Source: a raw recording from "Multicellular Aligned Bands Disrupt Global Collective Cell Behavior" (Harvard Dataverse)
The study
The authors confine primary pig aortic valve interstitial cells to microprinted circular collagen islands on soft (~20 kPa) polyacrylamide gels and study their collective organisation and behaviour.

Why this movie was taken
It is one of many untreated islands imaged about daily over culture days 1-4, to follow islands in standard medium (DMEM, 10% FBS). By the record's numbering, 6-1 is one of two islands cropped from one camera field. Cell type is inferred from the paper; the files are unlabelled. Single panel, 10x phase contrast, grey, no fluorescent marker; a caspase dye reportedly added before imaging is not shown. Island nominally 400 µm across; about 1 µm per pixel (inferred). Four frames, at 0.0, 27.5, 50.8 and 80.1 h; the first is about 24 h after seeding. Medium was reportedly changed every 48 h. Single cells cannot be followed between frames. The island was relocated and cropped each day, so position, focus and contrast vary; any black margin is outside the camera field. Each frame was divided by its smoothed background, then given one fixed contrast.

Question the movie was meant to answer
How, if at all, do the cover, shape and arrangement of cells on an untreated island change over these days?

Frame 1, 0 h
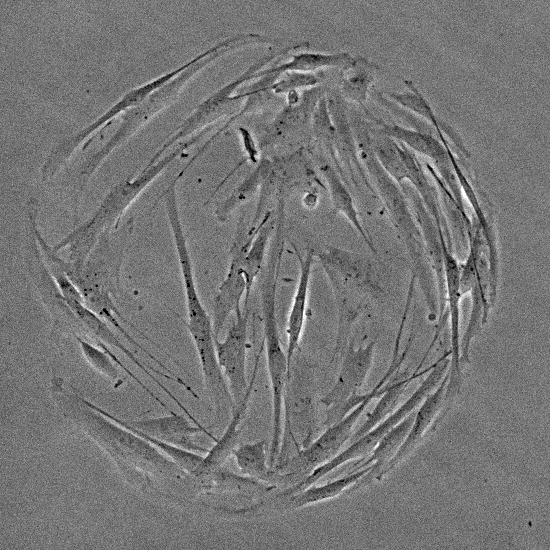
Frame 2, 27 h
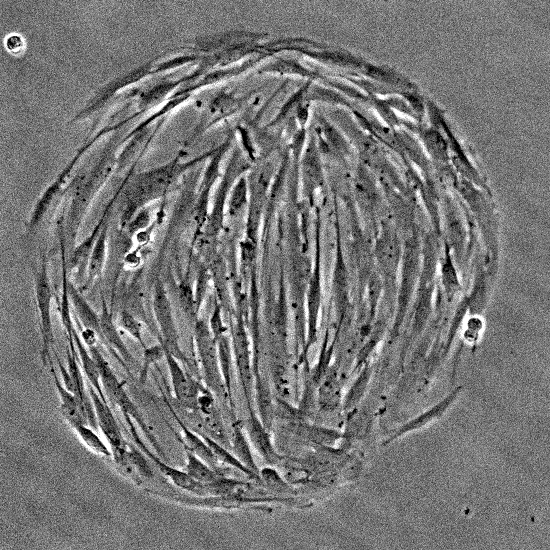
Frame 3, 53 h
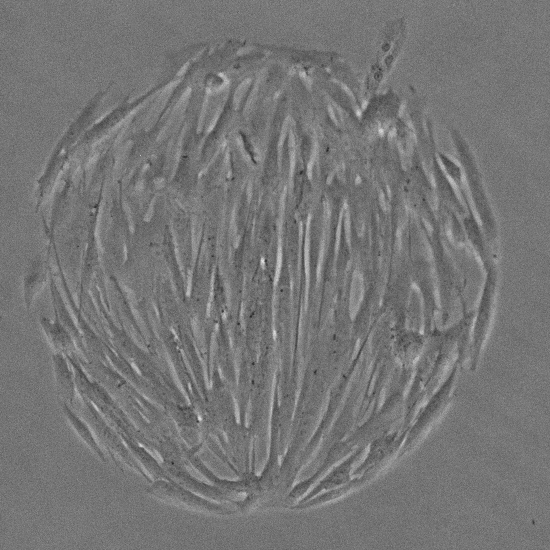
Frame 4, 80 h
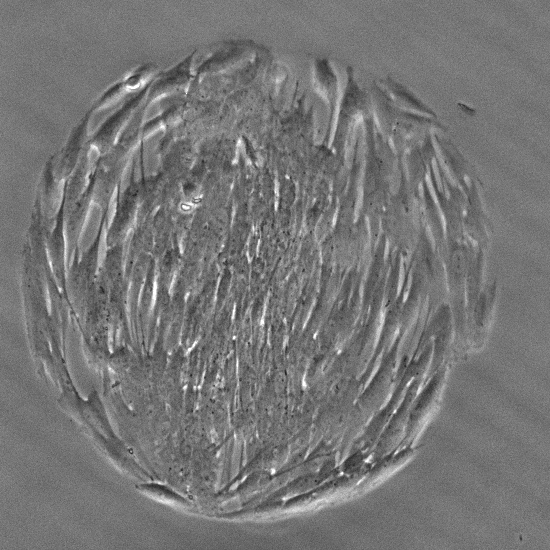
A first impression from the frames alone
The rim opens where cells meet it end-on. At 27 h an unbroken band of border cells covers the upper pole. At 53 h that band is a faint strip and the outline is flattened and notched. At 80 h finger-like cells meet the rim end-on with smooth gaps between them, while the flanks keep overlapping arcs. This order suggests that loss of edge-parallel cells precedes local opening. Inference: tension along the aligned bundle concentrates at the poles, where few cells run along the edge to resist it. Poor collagen or soft focus at this place are alternatives, and no force was measured.

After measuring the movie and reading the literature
Gaps favour the ends of aligned cell bands
In four small round islands of heart-valve cells, seven of nine edge gaps scored by eye on the last day lay near the ends of the central aligned band, but two did not, and neither the pulling force nor the proposed sequence of events was shown.

Stated first: the force, drug and collagen tests that the mechanism needs cannot be run on these files, and the proposed sequence, tested as far as daily frames allow, was not supported. What survives is a placement bias: seven of nine last-day gaps, in four untreated islands, lie within 25 degrees of the axis of the aligned core.

The picture in this island is largely right. At 27 h a band of cells runs along the upper rim. At 53 h a thin strip is left, with cells behind it pointing at the edge; at 80 h small gaps separate finger-like cells. Edge-parallel order at the top fell from 0.62-0.64 to 0.11-0.16 while the upper flanks stayed at 0.43 or higher. The main gap had been covered in all earlier frames, and the pole is no softer in focus than the right flank at 53 h. But the 53 h notch is elsewhere and has a strip of cell material or debris projecting from it, the lower pole never opened, a right-flank notch is deeper in the automated map, and total void did not grow after 27 h.

The other islands carry the bias: six of their seven gaps are polar. It holds when gap spacing within islands is kept (p = 0.004) and at a 10-degree cutoff (6 of 9, p = 0.0002). Scoring was by eye and not blind. The automated map agrees more weakly (p = 0.013) and slips to 0.08-0.09 without 28-1 or 12-2. Voids at 53 h showed no such bias (p = 0.44). Cropping, blur and debris could shift single cases, not the sharp gaps in 28-1 and 27-2.

As to order: gap sites did have low edge-parallel order the day before (n = 9, p = 0.009), but three were already open or fringed; without them n = 6, p = 0.13. Three sites opened with edge-parallel cells in place. Strips projecting from two islands suggest peeling, possibly after medium change.

Best reading: a contractile layer lets go more often where its band meets the edge end-on. Tension as cause is inference. The nearest paper I opened shows contractility-dependent radial edges and retraction in rat fibroblast islands, without a band. Fibroblast sheets also peel from their edges. The source could not be opened; its record lists traction with banding, and I recall, unverified, that its abstract reports detachment at band ends. Probably, then, this is the authors' own conclusion seen at the rim.

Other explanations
1. Peeling of edge cells by handling or medium change, end-on cells merely exposed afterwards (about 27 %; compatible with tension). For: strips project from the rim at 53 h in 2 of 4 islands, with fainter strands outside a third; fibroblast sheets detach from their edges after such disturbance. Against: it does not alone predict 7 of 9 gaps near the axis. The two strips themselves sit off axis by eye (about 30 and 75 deg).

2. Active turning of edge cells to radial, without detachment (about 10 %). For: contractility-dependent radial boundary alignment on circular islands of another fibroblast line. Against: here only part of the rim turns. Daily frames cannot separate turning from loss.

3. Poor collagen print as sole cause (about 3 %). Against: sites were covered earlier. Later loss or lifting of collagen is not excluded.

4. Focus, contrast, cropping or segmentation artefact (about 5 %). Contrast varies about threefold; 12-2 frame 4 is badly blurred; debris and black margin were masked by hand. Masking did not create the bias: unmasked pooled p = 0.001, though those extra voids are artefacts. Gaps in 28-1 and 27-2 frame 4 are sharp.

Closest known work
Nearest paper OPENED: PMC8478414 (passages). Rat embryonic fibroblasts on 344 um circular prints; boundary cells become radial over 48 h, needing contractility and cell-cell adhesion, and the layer retracts on soft substrates; active dewetting discussed. Same: end-on edge cells, retraction. Different: radial all round, on rigid substrate, no link to a central band. Left as new relative to it: only the placing of gaps near band ends (7 of 9 gaps, 4 islands).

PMC13274700 (passages opened): dense NIH-3T3 sheets detach from edges after shaking or medium change and contract most along the cell axis. Different: large sheets, scalpel release, no round islands.

PMC10334361 (source; could not be opened): by recollection, high traction at band ends with detachment, in the same cells. If confirmed, little is left as new.

PMC13469578 (abstract in search only): modelled interior holes from nematic order and defect stress.

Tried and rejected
First threshold segmentation missed narrow gaps; replaced by a finer void map against the hull, which still understates shallow gaps and picks up debris. Per-island rotation tests were mostly non-significant, so islands were pooled. Same-day link of voids with low edge-parallel order (frame 3 p = 0.010, frame 4 p = 0.024) was not used: a notch itself makes edge-perpendicular texture, and frame 1 gives the same (p = 0.004) when cover was incomplete; frame 2 gives none (p = 0.85). Voids in frames 1 to 3 showed no same-day axis bias (p = 0.83, 0.66, 0.44). Gap intensity was uninformative and one gap box included halo (texture 4.79). Registration on fixed marks: the outer dot moved up to about 20 px between visits and the rod was not segmented in frame 4, so sites were matched by angle on the fitted circle, not by gel marks.

